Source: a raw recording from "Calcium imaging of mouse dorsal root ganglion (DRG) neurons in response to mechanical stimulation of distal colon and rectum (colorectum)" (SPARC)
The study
The authors record sensory neurons in ganglia from T12 to S1, still connected to the distal colon and rectum (colorectum) in warm Krebs solution. They apply mechanical stimuli (distension, mucosal shear) and then chemicals to the colorectum, to characterise chemosensitivity of its afferents and locate them among the ganglia.

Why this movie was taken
It is one recording of many, not chosen for what it shows and possibly uneventful. It films the L2 ganglion of mouse 20200930 (saline group), ex vivo, widefield. VGLUT2 sensory neurons express GCaMP6f (brighter when calcium rises); only a small share serve the colon. The stimulus, read from the file name, is graded distension (steps from 15 to 60 mmHg); onset times are not recorded. Left: fluorescence, reduced in size. Right: the same field aligned, showing each spot's rise over baseline relative to its surroundings (black none, white 6%), lightly smoothed in space and time. The right panel hides field-wide changes; focus shifts, movement or debris can light it up, and rings or crescents during shifts are probably dust. 175 frames, one in 7 of 1225, so brief events can be missed. No time stamps (complete recordings last about 30 to 35 s); scale unknown.

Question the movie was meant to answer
Do any neurons in this ganglion change calcium during colorectal distension, and if so which, when and how?

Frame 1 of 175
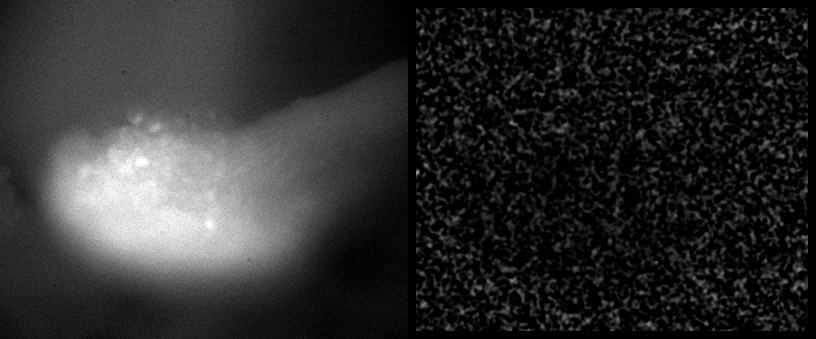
The L2 ganglion houses the cell bodies of sensory neurons, each sending one axon branch to peripheral tissue and another to the spinal cord; a tapering trunk, either spinal nerve or dorsal root, leaves it on one side. Few of these neurons, if any, should serve the colorectum: in mice tracing from the distal colon labels mainly L6, with fewer cells in S1 and T13 to L1 (PMC11263295), so L2 lies just beyond the usual range and most of its neurons serve skin, muscle and other targets. When distension stretches the gut wall, mechanosensitive endings depolarise and fire; spikes reaching the soma open voltage-gated calcium channels and GCaMP6f brightens. In a similar preparation from other work a single spike raised somatic GCaMP6f by about 3%, fading in 1 to 2 seconds, and low-threshold afferents answered every step from 15 mmHg while high-threshold ones joined from 30 mmHg (PMC6513768).

For now, the ganglion shows no localised calcium rise: the change panel holds only fine, scattered grain, none of it soma-sized and persistent enough to call a cell. Round somata are resolved along one margin and upper surface, while deeper neurons merge into a diffuse glow. A few somata stand out, but one frame cannot tell whether they carry more indicator, higher resting calcium or ongoing activity, or are damaged. Whether distension has begun is unknown.

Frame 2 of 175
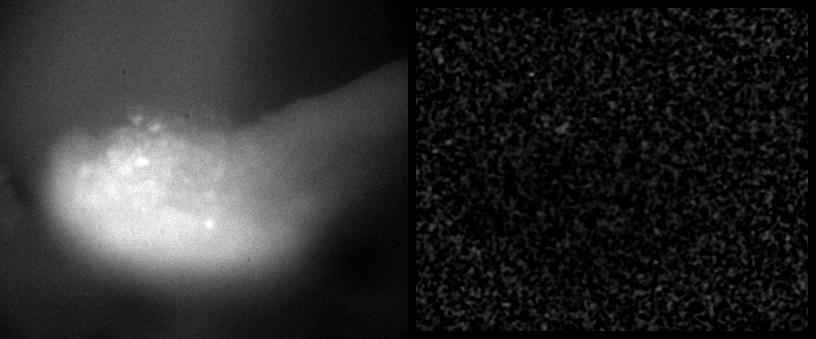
The ganglion stays quiet over this interval, roughly a fifth of a second if the recording is of usual length. No neuron shows a calcium rise that stands clear of the grain, and the same few marginal and surface somata remain the brightest at about the same level. Their steady brightness fits differences in indicator content or resting calcium better than a burst starting now, though so short a stretch cannot exclude sustained firing.

One faint patch in the change signal lies over the cluster of somata at the ganglion's upper margin. It is barely above its surroundings, so it could be a small calcium fluctuation in one of those cells or a slight shift of their sharp edges; only persistence or growth would make it a response. Two tiny points coincide with fixed dark specks and are probably dust. Nothing yet indicates that colorectal afferents here have been recruited, or that distension has begun.

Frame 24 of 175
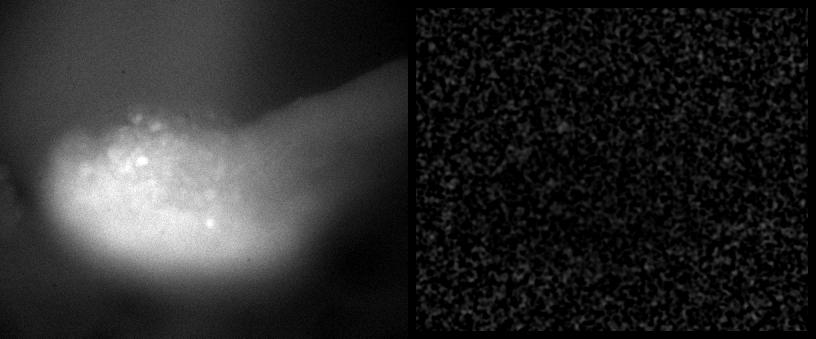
The ganglion remains electrically quiet for about four more seconds: no soma develops the calcium rise expected if distension had recruited a colorectal afferent in view. It does move, however. Around frames 8 to 10 the somata and nerve trunk shift together by a small fraction of a soma's width and then hold their new position. A first pressure step pulling on the ganglion through its nerves could do this, as could slow drift of the preparation, and one shift cannot separate them.

The faint patch at the upper margin persists on or beside one of the resolved marginal somata, a little over 1% above baseline and fairly steady up to frame 18. It dips near frame 20 and recovers only in part. It does not build. GCaMP6f should follow firing as a rise filling the soma and decaying over a second or so, whereas this cell slowly loses light relative to its surroundings from the first frame, so uneven bleaching or a slow change of focus explains it better than spikes. If distension has begun, its pressure is below threshold for the cells in focus, or no colonic afferent lies among them.

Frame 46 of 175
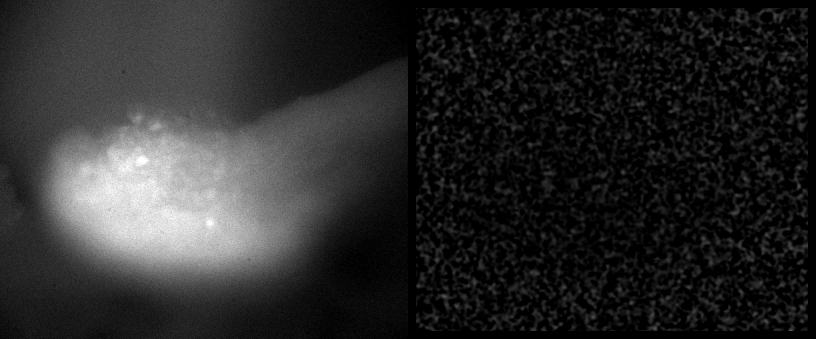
One neuron inside the ganglion now has a brief calcium transient, and it is real. The soma lies in the diffusely glowing tissue next to the brightest surface cell. It rises at frame 25, dips slightly, peaks again at frame 30 and is back in the grain by 33, reaching about 2 to 3% above its surroundings in the raw fluorescence as well. A weaker rise of about 1.5% follows at the same spot near frame 39. In other DRG work a single spike raised somatic GCaMP6f by about 3% (PMC6513768), so two or a few spikes about a second apart, diluted by light from neighbours, would give this double hump.

Movement does not explain it: the ganglion lies still while the cell brightens, and the later rise occurs with the tissue in another position. The ganglion returns toward its starting position at frames 32 to 33 and is displaced again, further than before, at 41 to 42. If these are a pressure release and a second step, the neuron fired about three seconds into the first hold, later than a stretch-evoked onset should be, and fired weakly again between holds. That favours spontaneous firing, though a late response, for example to a contraction of the gut wall, is possible. The patch at the margin keeps fading.

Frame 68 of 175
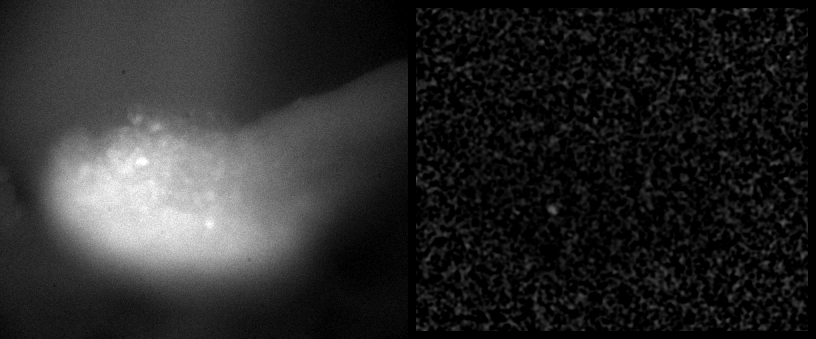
Two neighbouring neurons inside the ganglion now show calcium transients, one after the other. The first soma is the one next to the brightest surface cell that fired before, at the same place. It starts near frame 54, climbs over about a second to a peak at frame 60 of about 5% above baseline, and is nearly gone by 65. A second, about two to three soma-widths away, appears at 60, is clearest at 64 to 65 at a little over 2% and is weakening now. Because the second rises while the first falls, scattered light from one cell cannot explain both. The slow climb of the first suggests several spikes in a row, with calcium summing before it is cleared.

Both rises begin while the ganglion sits still in its second displaced position, so movement did not make them. The tissue returns at frames 64 to 66, just after the first cell has begun to fall. If the displacement marks a pressure step, the first neuron fired two to three seconds into the hold and stopped about when pressure was released. A late-responding afferent would fit, but spontaneous firing that happens to overlap the hold fits too, as does cross-excitation of the second cell, reported in other DRG work (PMC4602093). The rest of the ganglion stays quiet.

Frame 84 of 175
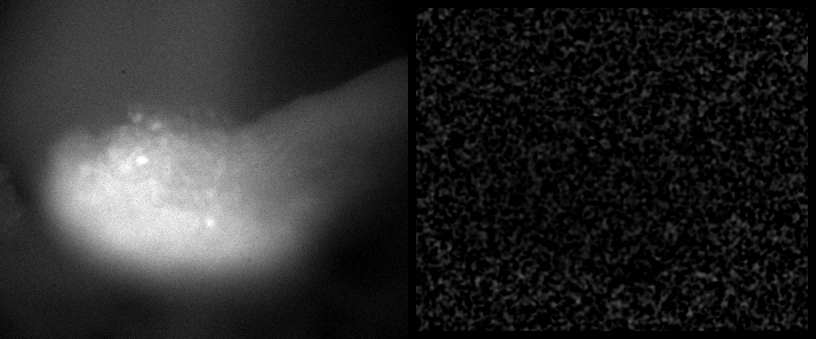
The ganglion falls quiet again for about three seconds. The second of the two neurons has lost its calcium signal by frame 71, roughly 1.4 seconds after its clearest point, and neither cell rises again beyond a flicker within the noise. That fall suits a brief burst, with calcium pumped out or taken up by organelles and GCaMP6f dimming as it unbinds calcium.

At frame 74 the ganglion jumps to a third displaced position, further than the first two, and stays there. The pattern now looks like the stimulus itself: each displacement lasted or is lasting several seconds, with a pause of under two seconds between, and each is larger than the last. Graded distension in steps of about five seconds, as used in a similar preparation (PMC6513768), would pull on the ganglion through its nerves in just this way, although pressure was not recorded. If so, this third step, probably the noxious 45 mmHg, has recruited no neuron in its first two seconds. The pair that fired before do not respond, which argues against both being rapidly adapting afferents driven by the onset of stretch. No other neuron joins in, so there is no sign of wider recruitment among the cells in focus.

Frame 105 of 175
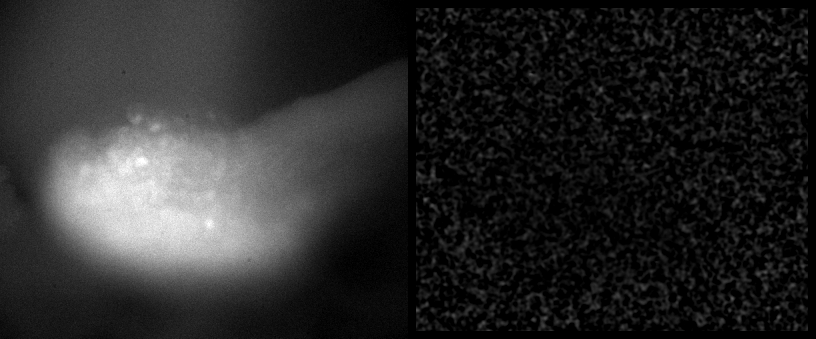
The ganglion stays silent for about four more seconds, and this covers most of what is probably the third pressure step. It holds its displaced position until frame 97, about four to five seconds in all, and returns at 98. No soma rises clear of the grain during the hold or after the release, and the two neurons that fired earlier remain at baseline. GCaMP6f should have returned to rest well before now, so a fresh burst as strong as the earlier ones should have been visible.

This is the strongest evidence so far against a colonic origin for those bursts. An afferent that responds to stretch should not skip a stronger step after firing during weaker ones: in other work both low- and high-threshold colorectal afferents responded at 45 mmHg (PMC6513768). Fatigue, or a gut wall that relaxed between steps, could still hide a response. Neurons firing only an occasional spike, or lying deep in the diffuse glow, could be active without showing here. The bright surface somata keep their glow, with no sign of new recruitment.

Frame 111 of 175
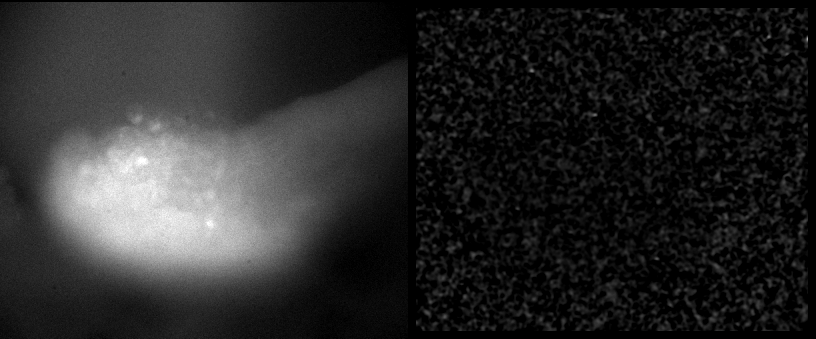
The ganglion is pulled into a fourth and largest displacement at about frame 107, but none of its neurons responds in the first second. The specks of dust fixed in the light path light up again beside the shifted tissue, as some did during the previous displacement; they are far smaller than somata and report movement, not calcium. This move follows the last return after the same short pause as before and is again bigger than the one before it, so it probably marks the 60 mmHg step rather than bath flow or handling, which would not be so regular.

The two neurons that fired earlier stay silent and the bright surface somata hold their glow. A few soma-sized areas look very slightly raised but do not exceed the grain. Afferents that signal the onset of stretch should have brightened by now, because GCaMP6f rises within a fraction of a second of firing. Slower responses could still follow while the pressure is held.

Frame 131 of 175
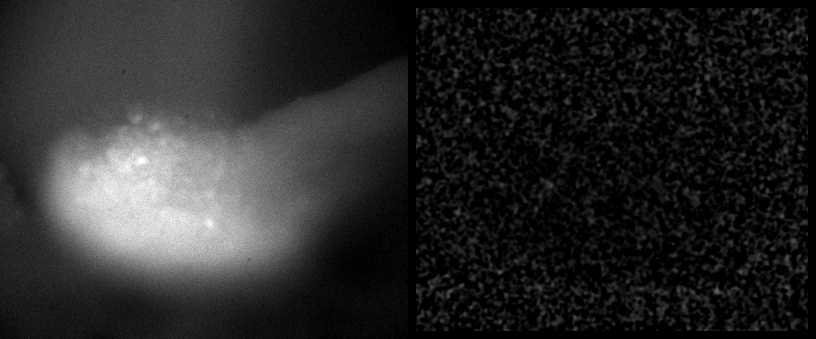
One neuron inside the ganglion fires again, late in the fourth displacement. A compact, soma-sized calcium rise of about 3% appears next to the brightest surface cell at frame 126, stays up through 129 and is only a faint trace at 131. It is at the place of the first neuron that fired earlier, to within a small fraction of its width, so it is almost certainly the same cell. A plateau of this length suggests a few spikes over most of a second, after which calcium is cleared within about half a second.

The ganglion stays displaced from frame 107 until about 130 and is back by 131 to 132, when the dust points fade. The burst therefore begins between three and four seconds into what is probably the strongest pressure step and ends about as it is released. That is too late for a response to the onset of stretch. Firing late in a hold recalls its earlier bursts and could mean a slow response, perhaps to a gut contraction, but the cell skipped the previous step altogether, so spontaneous firing fits at least as well. Its neighbour stays silent, and no wider recruitment is visible.

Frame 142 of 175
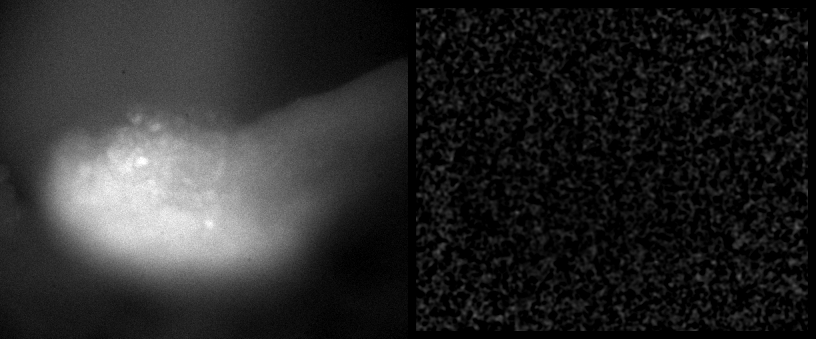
The ganglion is quiet again for about two seconds and lies close to where it rested between the earlier displacements. The last trace of calcium in the neuron next to the brightest surface cell is lost in the grain by frame 133 and does not clearly return, so its last burst was a single short event, not the start of sustained firing. Its neighbour and the resolved marginal somata also stay at baseline. The faint specks that come and go over the dim nerve trunk and bath are what photon noise would produce where fluorescence is low, and none persists as a cell would.

Four displacements of growing size have now come and gone, which matches a protocol of four distension steps and suggests the stimulus is over. The pause since the last return already exceeds the earlier ones. Across those steps the ganglion gave only a few brief transients in two cells, with no growth from step to step and none at the onset of a step. That looks more like sparse spontaneous firing than graded recruitment by rising pressure.

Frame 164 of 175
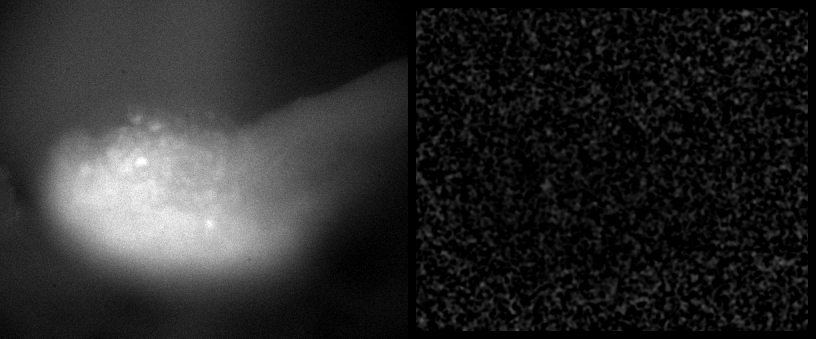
The neuron next to the brightest surface soma fires another brief burst, this time with the ganglion at rest. Its calcium signal is absent at frame 153, appears at 155, peaks at 157 as a compact, filled, soma-sized spot a little over 3% above its surroundings, and has faded by 161. A much weaker rise at the same spot near frames 163 to 164 may be a further spike. The rise takes under half a second and the fall rather longer, as GCaMP6f would report a few spikes and the clearing of calcium from the soma.

The site is that of the earlier bursts, so the same cell has fired again. The tissue does not move at all during this burst, and the last displacement ended four to five seconds earlier. If the four displacements were the pressure steps, the neuron can fire as strongly without distension as during it. That weakens the case for a colonic afferent and favours intermittent spontaneous firing, although an after-effect of the strongest step, or a contraction of the gut, cannot be excluded. Its neighbour and the marginal somata stay silent.

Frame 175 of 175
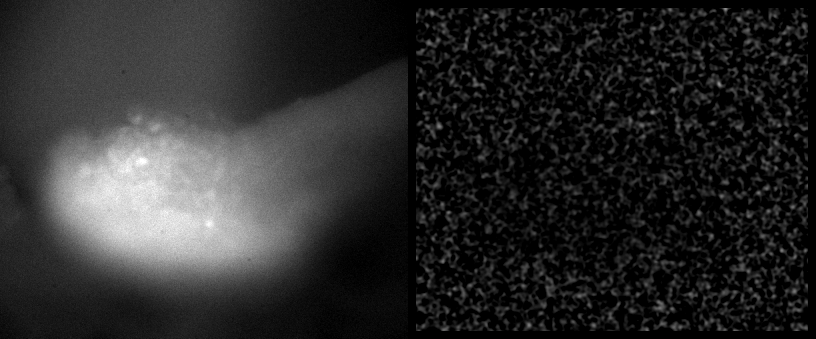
The ganglion ends the recording at rest and still in place. The neuron next to the brightest surface soma is at baseline by about frame 166. A flicker of about 1% at its site near frame 174 may be another spike, but it falls in the last, noisiest frames. Its neighbour shows nothing clear. The grain coarsens at frame 175 over nerve trunk and bath as well as ganglion, probably because temporal smoothing has fewer frames to average at the end; it is not recruitment.

Over the whole recording, one neuron fired at least four brief bursts and a neighbour one, each about 2 to 5% above baseline. Three of the four bursts came late in what were probably pressure steps and one came well after the last step; none came at an onset, and the third step drew no response. No cell held its calcium up through a step, and no growing set of cells joined in as graded pressure should produce. Sparse spontaneous firing is the simplest reading. Deeper or weakly firing afferents could have been missed, and only a recorded pressure trace and repeated trials could settle the cause.

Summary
The L2 ganglion holds sensory neuron somata. Few, if any, should serve the colorectum, because tracing from the mouse distal colon labels mainly L6, with fewer cells in S1 and T13 to L1 (PMC11263295). Spikes arriving from stretched endings should open calcium channels in the soma and brighten GCaMP6f. Times below assume a recording of 30 to 35 s.

The ganglion was mostly quiet. It was displaced four times, at about frames 9 to 32, 42 to 64, 74 to 97 and 107 to 130, each time further and for four to five seconds, with pauses under two seconds. These are probably the four distension steps pulling on the tissue; steps of five seconds at 15, 30, 45 and 60 mmHg were used in a similar preparation (PMC6513768). One neuron next to the brightest surface soma fired brief bursts at frames 25 to 31 (about 5 s), 55 to 64 (peak near 11 s), 126 to 130 (about 24 s) and 155 to 160 (about 29 s). A neighbour fired once, near frame 64, a little under a second after the first cell's peak. The ganglion ended at rest, its brightest somata glowing much as at the start apart from a slow dimming shared by the field, as bleaching would give.

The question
This movie answers it partly. Two neurons changed calcium: one at four separate times, always at the same place, and its neighbour once. Each rise was compact, about 2 to 5% above baseline and over within one to two seconds. Frames 46, 105 and 175 show the quiet between and after them. Whether distension caused any of this is doubtful. Pressure was not recorded, but if the displacements mark the steps, three of the four bursts began two to four seconds into a step, none at an onset, none during the third step, and one four to five seconds after the last. The steps fill just over half the recording, so this is no more overlap than chance would often give. No cell's response grew with pressure and no wider set joined in. In a second recording of the same ganglion at another focal depth, with the same displacements, the neighbour fired mainly after the last step, near its frames 141 and 160, and the first cell was nearly silent. Sparse spontaneous firing is the simplest reading; late or contraction-driven responses remain possible. Deep, weak or very brief responses could have been missed, so silence elsewhere does not exclude colonic afferents.

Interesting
1. One neuron burst repeatedly, about 5 to 6 s apart in each of two pairs, with about 12 s between pairs. That the cell recurs is clear; the cause is not. It may be spontaneously active, perhaps because dissection cut its axon, or may respond late in each hold, since three bursts ended close to a release. Record without distension, then repeat pressure-logged steps of varied length, and block conduction between gut and ganglion.

2. Two neighbouring neurons fired in overlapping succession. This could be cross-excitation, known from other DRG work to involve transmitters and satellite glial coupling (PMC4602093), or coincidence. Confidence is low, since it happened once, the first cell's other bursts left the neighbour silent, and in the second recording the neighbour fired mostly without the first, whose cell may then have been out of focus. Test whether the pairing exceeds chance over long recordings, and whether gap-junction or purinergic blockers abolish it.

3. The ganglion itself seems to report the stimulus: its position stepped four times by growing amounts, with nearly the same timing in the second recording. Confidence is high that it moved and moderate that pressure moved it. If a logged pressure trace confirms this, tissue position could supply the missing onset times for other recordings of the series. It also warns that calcium changes confined to these moments should be checked against movement.

